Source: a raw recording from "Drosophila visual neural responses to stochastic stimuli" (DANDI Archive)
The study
T4 (light edges) and T5 (dark edges) cells in the fly optic lobe detect motion by comparing signals from neighbouring points in space. T4 receives excitation from Mi1 and Tm3 and inhibition from Mi4 and the amacrine cell CT1. The authors altered ion channel expression in single cell types to ask how input timing relates to speed tuning.

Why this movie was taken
It is one of many recordings, made to measure the visual responses of specific cell types with and without channel manipulation. This is a living female control fly, no manipulation listed. Mi1 neurons express GCaMP6f (brighter when calcium rises). One fluorescence panel, 930 nm excitation. The clip is an excerpt, 0 to 59.69 s, 195 frames, each averaging 4 raw frames (about 0.31 s per frame, taking the stated 13 Hz as correct; the series header says 3 Hz), so faster changes are blurred. Visual stimuli were used in the session, but what was shown during this clip is not stored. Scale not recorded. Stored frames appear already motion-corrected; 273 raw frames were moved back, so black margins and jumps are artefacts. Uniform flicker or horizontal stripes are probably stray stimulus light. Lightly smoothed, fixed contrast, no bleaching correction; the view may be rotated or mirrored.

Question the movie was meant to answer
Does Mi1 calcium fluorescence change over time during the visual session, and if so, where and how fast?

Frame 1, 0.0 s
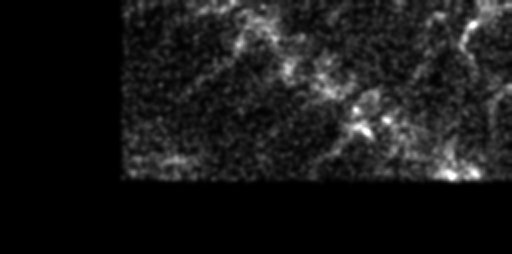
Mi1 neurons, seen here through GCaMP6f, relay brightness increases through the fly's medulla. From other work, each visual column holds one Mi1, whose neurite runs across the medulla and branches in set layers, mainly M1, M5 and M9/10. The lamina cell L1 releases glutamate, which is thought to inhibit Mi1 through chloride channels; when light rises, L1 hyperpolarises and releases less, so Mi1 depolarises. That synapse is not the whole story: removing the glutamate-gated channel from the whole brain abolishes light-on responses, but removing it from Mi1 alone does not, and GABA receptors contribute too (PMC6845231). Calcium then enters through voltage-gated channels and drives transmitter release, in M10 onto T4 dendrites, where Mi1 is one of the two main inputs (PMC5435463). Mi1 signals mostly in graded voltage, so calcium in its arbors tracks its output, though GCaMP and the 0.31 s averaging slow what we can read.

At the start, the arbors form a diagonal row of patchy clumps, probably neighbouring columns cut within one layer, with thin neurites leaving some of them, as expected for fibres linking layers. A few compact spots are much brighter than the other clumps. They could be branches with higher calcium, but more indicator, denser membrane or better focus would look the same. One frame therefore shows anatomy and resting or ongoing fluorescence, not yet a response.

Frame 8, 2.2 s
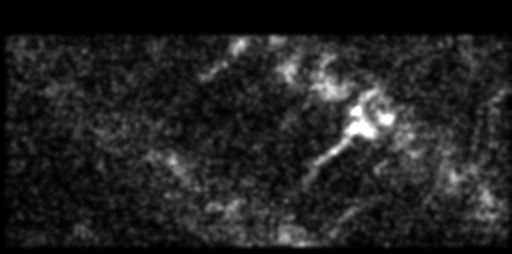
Individual Mi1 cells are raising and lowering calcium in their arbors within about a second, and neighbours do not do so in step. The brightest arbor gains GCaMP6f signal by 0.6 s, falls back by 1.2 s, then climbs to its strongest level at 1.8 s, almost 70% above its first value, and stays high at 2.2 s. The clump beside it peaks earlier, at 1.5 s, and is fading by 2.2 s. In the strongest rise the attached neurite brightens with its arbor, as expected if depolarisation spreads along the cell and opens calcium channels throughout. Column-by-column timing would fit local contrast reaching different points of the eye, but the stimulus is unknown.

The cropping of the field changes at 1.8–2.2 s, but this is an alignment artefact, because the arbors themselves hold their sideways position. A change of focus remains possible, since the outer neurite beyond the row dims while the arbor is at its brightest; that opposite change at least rules out extra light as the cause of the late rise. The new crop also uncovers a second, fainter band of arbors, probably another medulla layer, toward which the bright neurite runs.

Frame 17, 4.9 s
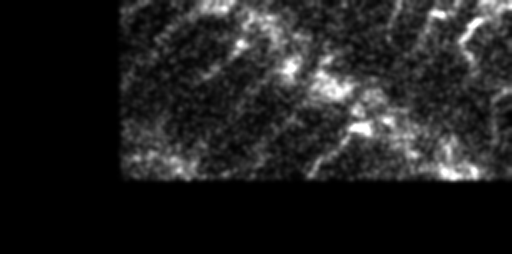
The Mi1 arbors go through a shared fall and rise in GCaMP6f signal, unlike the earlier column-by-column changes. The strongest arbor and its neurite fade from 2.2 s, the arbor in steps, with a partial return at 3.1–3.4 s before a low at 3.7 s, when the adjacent clumps are dim too. That arbor recovers by 4.0 s to a little under its 2.2 s level, the far arbor brightens from 4.0 s to a maximum at 4.6 s, and by 4.6–4.9 s most of the row is bright, with the visible part of the deeper band also stronger. If this is calcium, the decay would reflect closing channels and calcium extrusion, slowed by the indicator, and the rise a depolarisation shared by many columns, as widespread brightening would cause through reduced L1 inhibition.

The large changes in cropping from 4.0 s do not mean that the brain moved far, because the arbors stay nearly aligned sideways. A change of depth is still a good alternative, since fine neurites sharpen along with the arbors at 4.9 s. The outer neurites on the other side of the row, probably cell-body fibres or links to a more distal layer, also return to view; they are somewhat brighter than in the first second, so the rise is not confined to the arbors.

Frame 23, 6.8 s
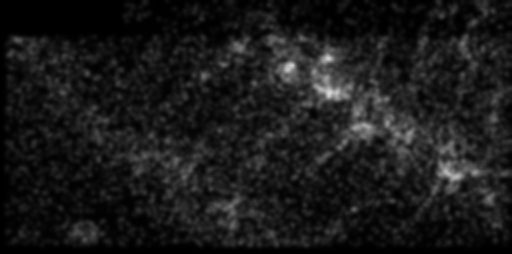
The Mi1 arbors lose the shared brightness of 4.9 s and then change unequally. The arbor with the long neurite fades to a low at 5.8 s, neurite included, and both partly return by 6.2 s. Over the same second the large neighbouring clump dims much less, and the next clump along the row is bright again at 6.2 s. Neurites on the other side of the row stay bright at 5.8 s, so a uniform loss of light cannot explain that low. Calcium clearance in one column after its L1 inhibition returned would fit, but small depth changes could too, because the arbors' outlines also change.

The field-wide dimming at 5.2 and 6.8 s coincides with position jumps, and at 6.8 s the fine neurites blur out as well, so neither is good evidence of falling calcium. This weakens the 4.9 s idea of a shared depolarisation. The deeper band, uncovered again at 6.8 s, is faint and gives no sign of a response.

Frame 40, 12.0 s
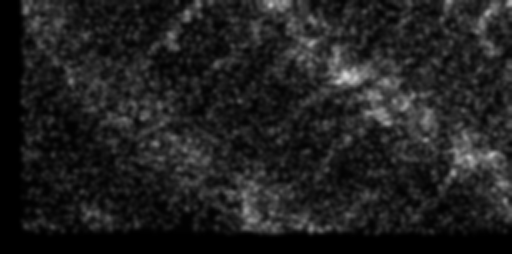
Mi1 arbors in several columns brighten together and fade again within about a second, a shared change that could be a calcium rise. From 7.7 to 8.6 s the large clump gains about 60% in GCaMP6f signal, and the neighbouring arbor and arbors further along the row gain less; all fall by 9.2 s. The tissue keeps the same sideways position throughout. A brightness increase reaching many columns could release them from L1 inhibition together and open calcium channels. However, the winding outer neurites brighten and fade on the same schedule, the dark tissue between the layers is briefly brighter at 8.6 s, and a thin neurite sharpens then, so depth movement or some added light could contribute. The clump's larger gain is the part those explain least well.

The large clump stays moderately bright at 10.2 s, while the arbor with the long neurite does not: once the strongest in the row, it has declined in steps since 1.8–2.2 s to less than half its peak, and it is still there at 12.0 s, after several chances to recover. Its compact spots have gone as well, so a slow drift in depth is more likely than calcium clearance lasting ten seconds. After a change of cropping at 11.1 s, the deeper band is visible again and clearer at 12.0 s, but without a stable baseline this is not yet a response.

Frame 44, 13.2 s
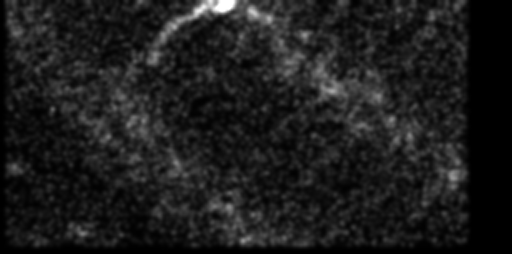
The Mi1 arbors of the main row show no clear calcium response from 12.0 to 12.6 s, when they keep similar GCaMP6f brightness, and then they dim by about a quarter to 13.2 s. The dimming and blur at 12.9 s are unreliable, because that frame averages differently aligned raw frames. At 13.2 s the tissue is well aligned again and the row is still dim, so part of the fall may be real, from reduced calcium or a changed depth.

A curved neurite running toward the deeper band behaves in the opposite way. It strengthens gradually from 11.4 s rather than with a single jump, and by 13.2 s it is more than twice as bright and ends in an intense spot at the edge of the field. That spot lies on ground already sampled at 11.4–11.7 s, when it was about a third as bright, so it has not simply come into view. The near part of the deeper band also gains signal. Rising calcium in an Mi1 process linking layers could do this, while neighbouring columns rest. A section tilting slowly in depth, bringing the fibre into focus as the row leaves it, would look the same and explains the opposite signs more simply.

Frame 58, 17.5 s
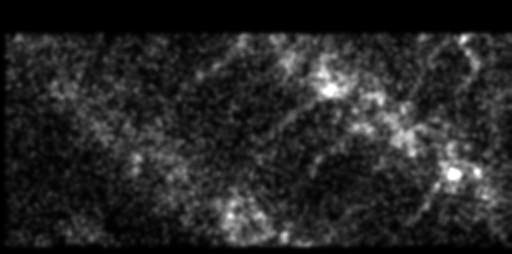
Mi1 arbors in many columns reach their brightest shared state since 13.2 s, and the deeper band brightens with the row. The row begins to recover at 13.8 s, two of its arbors strengthen at 15.1–15.4 s, and the whole row sinks to a low at 16.9 s before nearly doubling its GCaMP6f signal by 17.5 s. By then arbors along the row, their neurites and a clump in the deeper band are all bright, and the tissue between the layers gains far less than the row, which argues against stray light alone. Because each Mi1 spans several layers, a depolarisation spreading through the cells could raise calcium in both bands together and increase transmitter release, presumably including that onto T4.

Sideways movement explains little, since the arbors stay aligned while only the cropping changes. Focus matters more: fine neurites sharpen everywhere at 17.5 s, partly because the preceding frames average raw frames with different cropping. The curved fibre falls away gradually from 13.5 to 16.0 s and stays dim at 16.9 s, so it does not follow the row's final low and rise.

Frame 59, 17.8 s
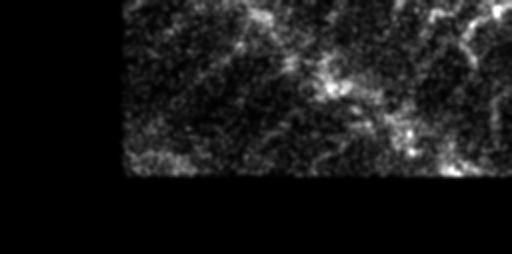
The Mi1 arbors give no clear new calcium response in this 0.3 s step. The row loses about a seventh of its GCaMP6f signal, with the large clump and the side neurite falling slightly more than the middle of the row. That is the size and speed of an early decay from the 17.5 s peak, as calcium channels close and calcium is extruded, but it rests on one frame.

The tissue itself stays in place sideways; only the cropping has changed. The deeper-layer clump that was bright at 17.5 s now lies in a blank margin, so its absence cannot be read as calcium clearance. In the same way, the winding neurite on the other side of the row can now be followed to an intense spot, with another thin fibre beside it, because that strip was blank in the previous frame. Where the winding neurite is visible in both frames, its brightness hardly changes. These outer fibres are probably Mi1 processes running toward a more distal layer or the cell bodies.

The step therefore neither strengthens nor weakens the calcium reading of the joint brightening at 17.5 s.

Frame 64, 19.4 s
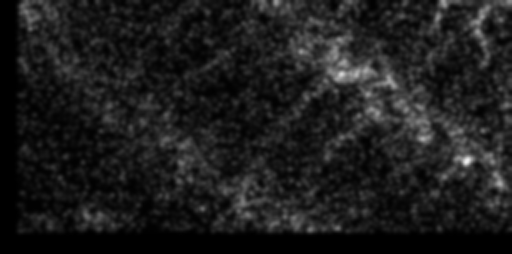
The Mi1 arbors dim together and recover within about a second while the tissue keeps nearly the same sideways position. The row falls slightly from 17.8 to a low at 18.5 s, then brightens along most of its length by 18.8 s. A shared loss and return of depolarisation could do this, with calcium extruded and then let back in. However, the winding outer neurite fades and returns on nearly the same schedule, and fine processes on both sides blur and sharpen with the row, so a depth oscillation is at least as likely.

The 19.1 s frame is more selective: the large clump and its side neurite weaken, while the small arbor beside it and that arbor's own neurite lose little. This may be column-specific calcium, but it rests on one frame.

At 19.4 s the row is a little dimmer again, and the whole picture steps sideways as the cropping changes, which is an alignment artefact rather than evidence that the brain moved. The deeper band is now exposed as a long, faint strip roughly parallel to the row, as expected of a second medulla layer, but without a preceding baseline it shows no response.

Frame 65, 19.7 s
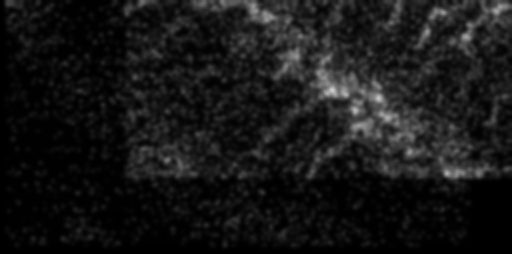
The Mi1 arbors show no clear calcium response in this step. The main row keeps almost exactly the GCaMP6f level it had at 19.4 s. A few arbors in the middle of the row look more distinct against the large clump, but this is one frame and small next to earlier fluctuations, so it is at most a hint of unequal activity between columns. The bright arbor farther along the row now lies at the edge of the cropped area, so its weaker look says little about calcium.

The deeper band seems to fade, but this frame blends raw frames with different alignment, so part of the band is averaged with empty margin and its dimming cannot be read as calcium clearance. On the row's other side, the winding neurite can be followed farther and another thin fibre enters view, again because the cropping has changed rather than because the brain has demonstrably moved. Mi1 calcium was probably steady, though a modest change could be hidden.

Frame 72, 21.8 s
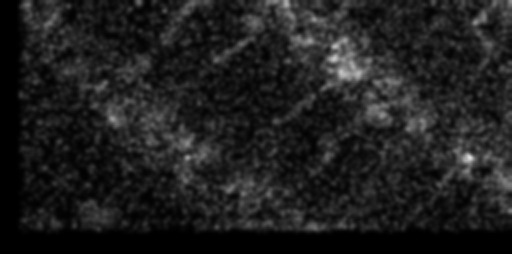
Mi1 arbors in both layers brighten together at the end of this interval, with the deeper band now in view long enough to provide a short baseline. From 20.0 s the main row is dimmer and patchy, and stays low through 21.2 s. Its large clump gains some GCaMP6f signal at 21.5 s and about 50% by 21.8 s, when parts of the deeper band and a spot farther along the row also strengthen. Tissue between the layers stays dark. Depolarisation spreading along each cell could open calcium channels in both arbors, and the clump's larger gain could reflect stronger drive to its columns.

Focus remains at least as likely: thin neurites crossing the gap sharpen at 21.8 s, and one near the row becomes distinct. The frames at 21.2–21.5 s average raw frames with different alignment, which probably also blurred the arbors and exaggerated the rise. The deeper band was already diffusely visible at 21.2 s, so its change is smaller than the clump's. A calcium rise is possible but rests mainly on one frame.

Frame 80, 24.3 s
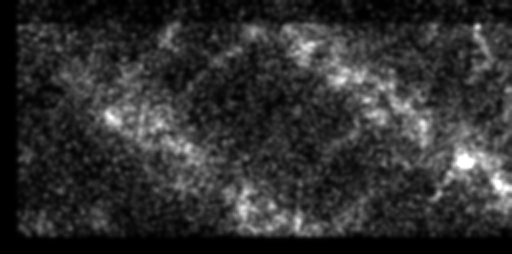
Mi1 arbors in both layers reach their strongest joint signal yet, ending a spell of low fluorescence in the main row. The row stays low from 22.2 to 23.7 s, then doubles its GCaMP6f signal by 24.3 s, most of it in the last 0.3 s; the far arbor more than doubles in 0.6 s. The deeper band does not share the whole low: the part nearest the curved neurite, and the neurite itself, gain signal through 23.4–24.0 s while the row is dim, much as they did around 13 s. At 24.3 s both bands are bright. A depolarisation shared across columns could open calcium channels in both arbor layers this fast, and stronger local drive could explain the far arbor.

Sideways position at 24.3 s nearly matches 21.8 s, making the comparison fairer: the deeper band and far arbor roughly double, while the large clump gains only about 15%. Such unequal gain could reflect different drive to different columns or a different depth. Part of the preceding low was blurred by averaging differently aligned frames, and the curved neurite's apparent fading at 24.3 s is largely cropping at the field's edge. Calcium is a good candidate for the abrupt rise, particularly in the far arbor, but the peak rests on one frame.

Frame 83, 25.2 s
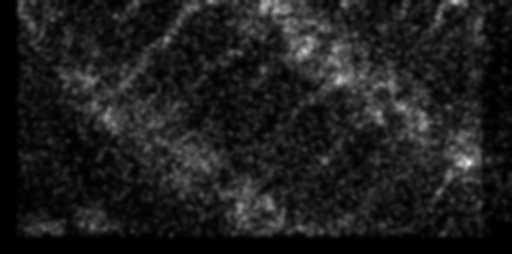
The far Mi1 arbor stays intense until 24.6 s, so its peak no longer rests on one frame as I wrote at 24.3 s; it then loses about half of its GCaMP6f signal by 25.2 s. Both arbor layers follow this course, brightest at 24.6 s, weaker at 24.9 s and dim at 25.2 s. A drop over about 0.6 s fits repolarisation as L1 inhibition returns: calcium channels close, calcium is extruded and the indicator unbinds. A strong rise that soon sags would also fit Mi1's known response to light onset, a transient peak followed by a lower plateau (PMC13211874). Output to T4 would then presumably fall too.

Matching arbors stay aligned, and the change in cropping at 24.9–25.2 s does not show that the brain moved sideways. Depth is still in doubt: the deeper band blurs while a long neurite running toward it becomes traceable along more of its length and remains distinct at 25.2 s. The dark tissue between the layers also dims, by a smaller amount, so falling stray light may contribute. The far arbor remains the strongest candidate for a local calcium transient; the layer-wide fall is ambiguous.

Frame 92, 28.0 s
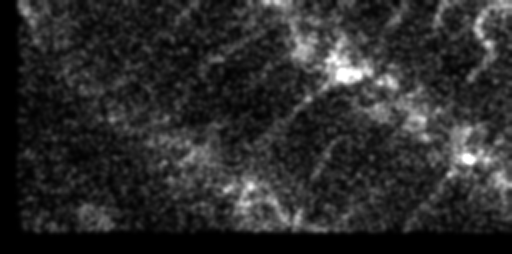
Mi1 arbors along the whole main row go through a large shared rise, within which the large clump then stands out. Both layers sink to a low at 26.2 s, and by 26.8 s the row has nearly doubled its GCaMP6f signal, with the deeper band rising strongly too. Over the next 0.6 s the arbors farther along the row lose about a quarter of that gain or more, while the large clump with the side neurite keeps nearly all of it; it peaks at 28.0 s, when the others brighten again. Its neurite strengthens with it, as expected if depolarisation opens calcium channels along the cell. A drive shared by many columns, sustained longer in one of them, could produce this, presumably with more acetylcholine reaching T4.

Sideways position holds. But the outer winding neurite more than doubles with the row at 26.8 s and again at 28.0 s, and the tissue between the layers brightens briefly at 26.8 s, so depth or stray light may add to the shared part. The clump's persistence at 27.1–27.7 s, while the outer neurite falls back, is harder to explain that way and is the better calcium candidate. The part of the deeper band farthest along fades again after 26.8 s. The far arbor also re-brightens to a compact spot, so its earlier fall was reversible.

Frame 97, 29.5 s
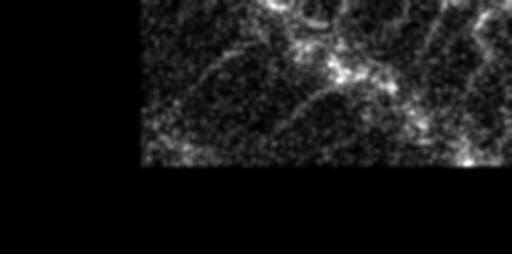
The Mi1 arbors that peaked at 28.0 s lose part of their GCaMP6f signal while the brain stays nearly still sideways, making this one of the cleaner declines. The large clump drops mostly by 28.3–28.6 s, to about three quarters of its peak, then holds a moderate level. This would fit partial repolarisation, with some calcium channels closing and extrusion bringing calcium to a lower plateau as L1 inhibition returns. However, its side neurite stays traceable and is, if anything, clearer at 28.3 s, so the fall was not uniform along the cell, and depth could contribute.

Columns diverge again. In the deeper band, the looped arbor nearest the gap fades into diffuse signal by 29.2 s, while a neighbouring clump persists. An arbor farther along the main row strengthens at 29.2 s as the far arbor weakens. Unequal drive could produce this, but the loop's changing outline suggests a drifting section.

At 29.5 s the field is cropped by an alignment artefact. The arbors that remain in view have not moved and the row keeps its level, so the plateau continues. The loop now lies in the blank margin, and its absence is not calcium clearance.

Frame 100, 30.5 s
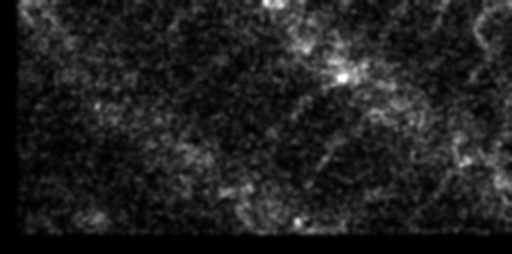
The Mi1 arbors lose GCaMP6f signal in both layers until 30.2 s, then recover unequally. The tissue stays in place sideways throughout, although the cropping changes at 29.8 s, so the fall can be compared fairly: the row loses about a third of its signal in 0.6 s. The large clump in the main row weakens until 30.2 s and regains a compact bright spot at 30.5 s, whereas the far arbor, still intense at 29.8 s, fades and stays low. Renewed depolarisation in one column while calcium is cleared in another could do this, meaning unequal output to T4.

Depth probably contributes. The clump's side neurite, continuous at 29.5 s, almost vanishes and returns only as short segments, while the far arbor resolves into thin processes, as if different parts of these cells were sampled. The outer winding neurite also dips and returns with the clump. In the deeper band, the looped arbor is diffuse until it regains its outline at 30.5 s, so its fading by 29.2 s was reversible, but a drifting section explains that as well as calcium.

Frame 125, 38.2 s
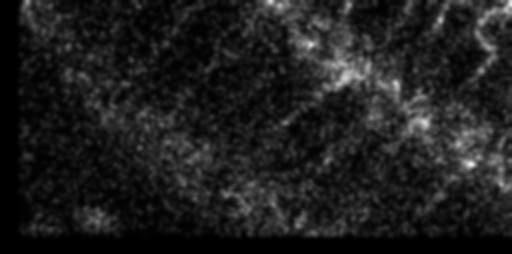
Mi1 arbors along the main row lose GCaMP6f signal gradually from 31.4 to 34.5 s, by about a third, then regain it in one abrupt step: at 35.1 s the row is about 60% brighter than 0.3 s before, and the far arbor and outer neurites jump with it. The row then fluctuates around a high level, dipping at 36.3 and 37.5 s and peaking at 37.8 s, before easing by 38.2 s. So fast a rise followed by several seconds of uneven signal would fit visual drive switching on, with L1 inhibition lifted repeatedly and output to T4 presumably raised.

The layers do not stay matched. While the row sinks, the curved neurite and the nearest part of the deeper band climb to a maximum around 34.2 s, as they did near 13.5 and 24.0 s. The three maxima are about 10 s apart, and at 24.3 and 35.1 s an abrupt rise of the row followed within a second, which suggests a repeating cause such as stimulus blocks. That general alternation cannot come from a loss of light. Opposite activity in different columns is possible, but a section that tilts slightly with each cycle is at least as likely: the outer winding neurite dips and returns with the row. By 38.2 s the near deeper band has faded while the row persists.

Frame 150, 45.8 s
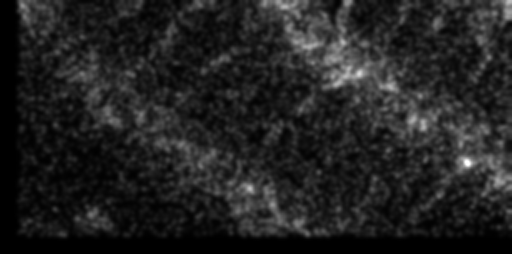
Mi1 arbors in both layers brighten together at 38.8–39.4 s, fall by almost half by 40.6 s, stay mostly low until 44.3 s, and then recover abruptly. The low is broken only by a brief partial return at 40.9–41.2 s and a weaker one near 42.8 s. From 44.3 s the row nearly doubles its GCaMP6f signal within 0.9 s to a peak at 45.2 s, with the far arbor, the large clump and the deeper band rising together, and it eases by 45.8 s. A drive that ends near 39.4 s and resumes near 44.6 s could explain this, with calcium cleared during the pause and output to T4 presumably following.

The curved fibre and the nearest part of the deeper band again run opposite to the row, climbing from 40.6 s to their maximum near 44.0–44.3 s and falling once the row returns. This is the fourth such maximum, about 10 s after the last, so the alternation is a regular feature of the recording. The outer winding neurite is nearly lost as the curved fibre peaks, so general light loss cannot explain the pattern. Sideways position shifts only slightly; a section that tilts in each cycle, or columns driven in opposite phases, could produce the opposite signs.

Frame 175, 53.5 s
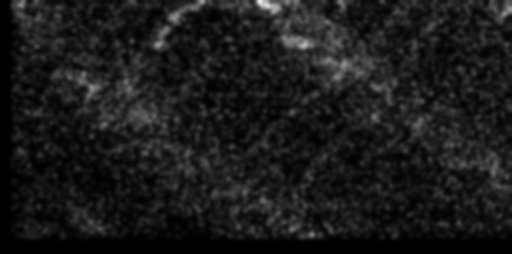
Mi1 arbors along the main row hold a fluctuating high GCaMP6f signal for about four seconds, then lose it abruptly. The row is strongest at 48.0 s, still bright at 48.9 and 49.5 s, and drops by about 30% in one 0.3 s step at 49.8 s, with the brain nearly in place sideways. The large clump and its side neurite strengthen together, and the far arbor stays intense through 49.2 s before its compact spot largely vanishes. Repeated depolarisation followed by calcium clearance when the drive ended could produce this, raising output to T4 while it lasted. However, the deeper band changes less than the row, while the outer fibres sharpen with the row, so depth may contribute.

Afterwards columns differ: part of the large clump is bright again at 51.1 s, and a small arbor with a fine process stands out at 52.3 s, though each is brief.

By 53.5 s the row is at its lowest and the curved fibre has risen again, about 10 s after its previous maximum. The bright spot now at the field's edge is an arbor of the main row that has often been as bright; it is separate from the curved fibre and is not the spot seen on that fibre at 13.2 s. The recurrence fits a repeating cycle better than chance movement of the brain, whether the cycle acts through calcium, depth or both.

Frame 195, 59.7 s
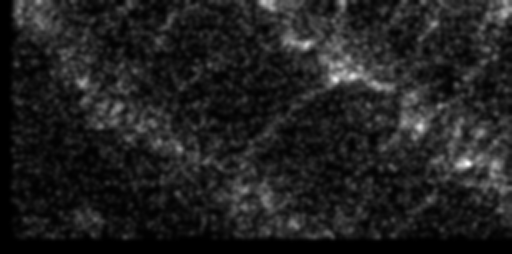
Mi1 arbors in both layers regain GCaMP6f signal by 54.5–54.8 s, then pulse every couple of seconds: dimmer at 55.4–56.0 s, brightest at 56.3 s, bright again at 58.2–58.5 s, low at 58.8–59.1 s, and recovering at 59.4–59.7 s, though short of the 56.3 and 58.5 s levels. The tissue is nearly in place sideways. The far arbor leads with an intense compact spot at 54.5 s, while the large clump is strongest at 56.3 s. Unequal drive could produce these column differences, and shared repolarisation then renewed depolarisation the later dips and returns, presumably with output to T4 following.

Depth remains an alternative. An outer fibre stays bright at 58.8 s while the side neurite shrinks to a stub, and the curved fibre fades as the row recovers. At 59.7 s the side neurite can be followed across most of the gap toward the deeper band, supporting the view that Mi1 processes link these layers.

Over the clip, Mi1 fluorescence fluctuates within about 0.3–3 s and also cycles about every 10 s, the row high for several seconds and then low while the curved fibre rises. A cycle this regular would be expected from repeated stimulus blocks, but without the stimulus times or a stable focus no single change can be assigned confidently to a visual response.

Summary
Mi1 neurons carry brightness increases through the medulla. From other work, light reduces inhibitory glutamate release from L1, Mi1 depolarises, calcium enters and acetylcholine excites T4; other inputs share in this, since Mi1 still responds to light after losing its own glutamate-gated chloride channel (PMC6845231). Here GCaMP6f shows two bands of Mi1 arbors, probably two medulla layers, with thin neurites in the dark gap between them.

Single arbors changed out of step within about a second (0.6–2.2 s). The arbor that was then brightest declined in steps to less than half its peak by 6.8 s and never regained it. From then on the main row alternated between several seconds of high, fluctuating signal and several seconds of low signal, repeating about every 10 s: high around 24.3–29.5, 35.1–39.4 and 44.9–49.5 s, low around 20–24, 32–35, 40–44 and 50–54 s. Rises could be abrupt, as at 24.3 and 35.1 s, and so could falls, as at 49.8 s. A curved fibre and the nearest part of the deeper band ran roughly opposite, peaking near 13.5, 24, 34, 44 and 53.5–54 s.

The large jumps in cropping are alignment artefacts; the tissue hardly moved sideways beyond them. Changes of depth, however, probably contribute.

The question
Yes, with limits. Mi1 fluorescence clearly changes in both arbor layers, within about 0.3–3 s, sometimes in single columns and more often across many, and on top of this the row follows a cycle of about 10 s. Two other control flies from the same dataset show bursts in their Mi1 arbors repeating at about the same interval, one of them with a nearly still brain and both arbor bands rising together. Stimulus-driven calcium is therefore the likeliest cause of the shared cycle. Mi1's known response to light onset, a transient peak and then a lower plateau (PMC13211874), resembles the sharp rise at 24.3 s and the fall after it. The best local candidates are the far arbor's peak at 24.3–24.6 s and the large clump's persistence at 27.1–27.7 s while its neighbours dimmed.

The movie does not show how much is calcium. The outer neurites brighten and dim with the row, and fine neurites sharpen or vanish with many of the changes. Without stimulus times or a calcium-independent reference, no single change can be called a visual response, and true kinetics are blurred by averaging and GCaMP.

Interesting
1. The curved fibre and the nearest deeper band rose while the main row was low, in each of five cycles. They could belong to columns driven in the opposite phase, or the brain could tilt slightly with each cycle, perhaps as the fly moves. Sure of the alternation, unsure of its cause; the two other control flies showed no such opposite region, which favours tilt. Test with fast volumetric imaging of Mi1 cells carrying GCaMP and a red reference, with stimulus times recorded and the legs filmed. In other work, octopamine acts on optic-lobe neurons such as Lawf2 during active behaviour (PMC13211874), so repeat with its signalling blocked.

2. The far arbor repeatedly returned to a compact bright spot (24.3, 28.0, 44.6, 48.0 and 54.5 s). It could be a release site with strong calcium entry, or simply a thick or indicator-rich branch. Low confidence. Test by co-labelling active zones and imaging during repeated flashes, with and without calcium-channel knockdown.

3. The brightest arbor of the first seconds, with its long neurite, faded and did not come back although its neighbours did. A slow drift in depth is the simplest reading, since its compact spots vanished too; a local adaptation of that column is possible. Moderately confident. Test by taking a short depth stack before and after the recording.

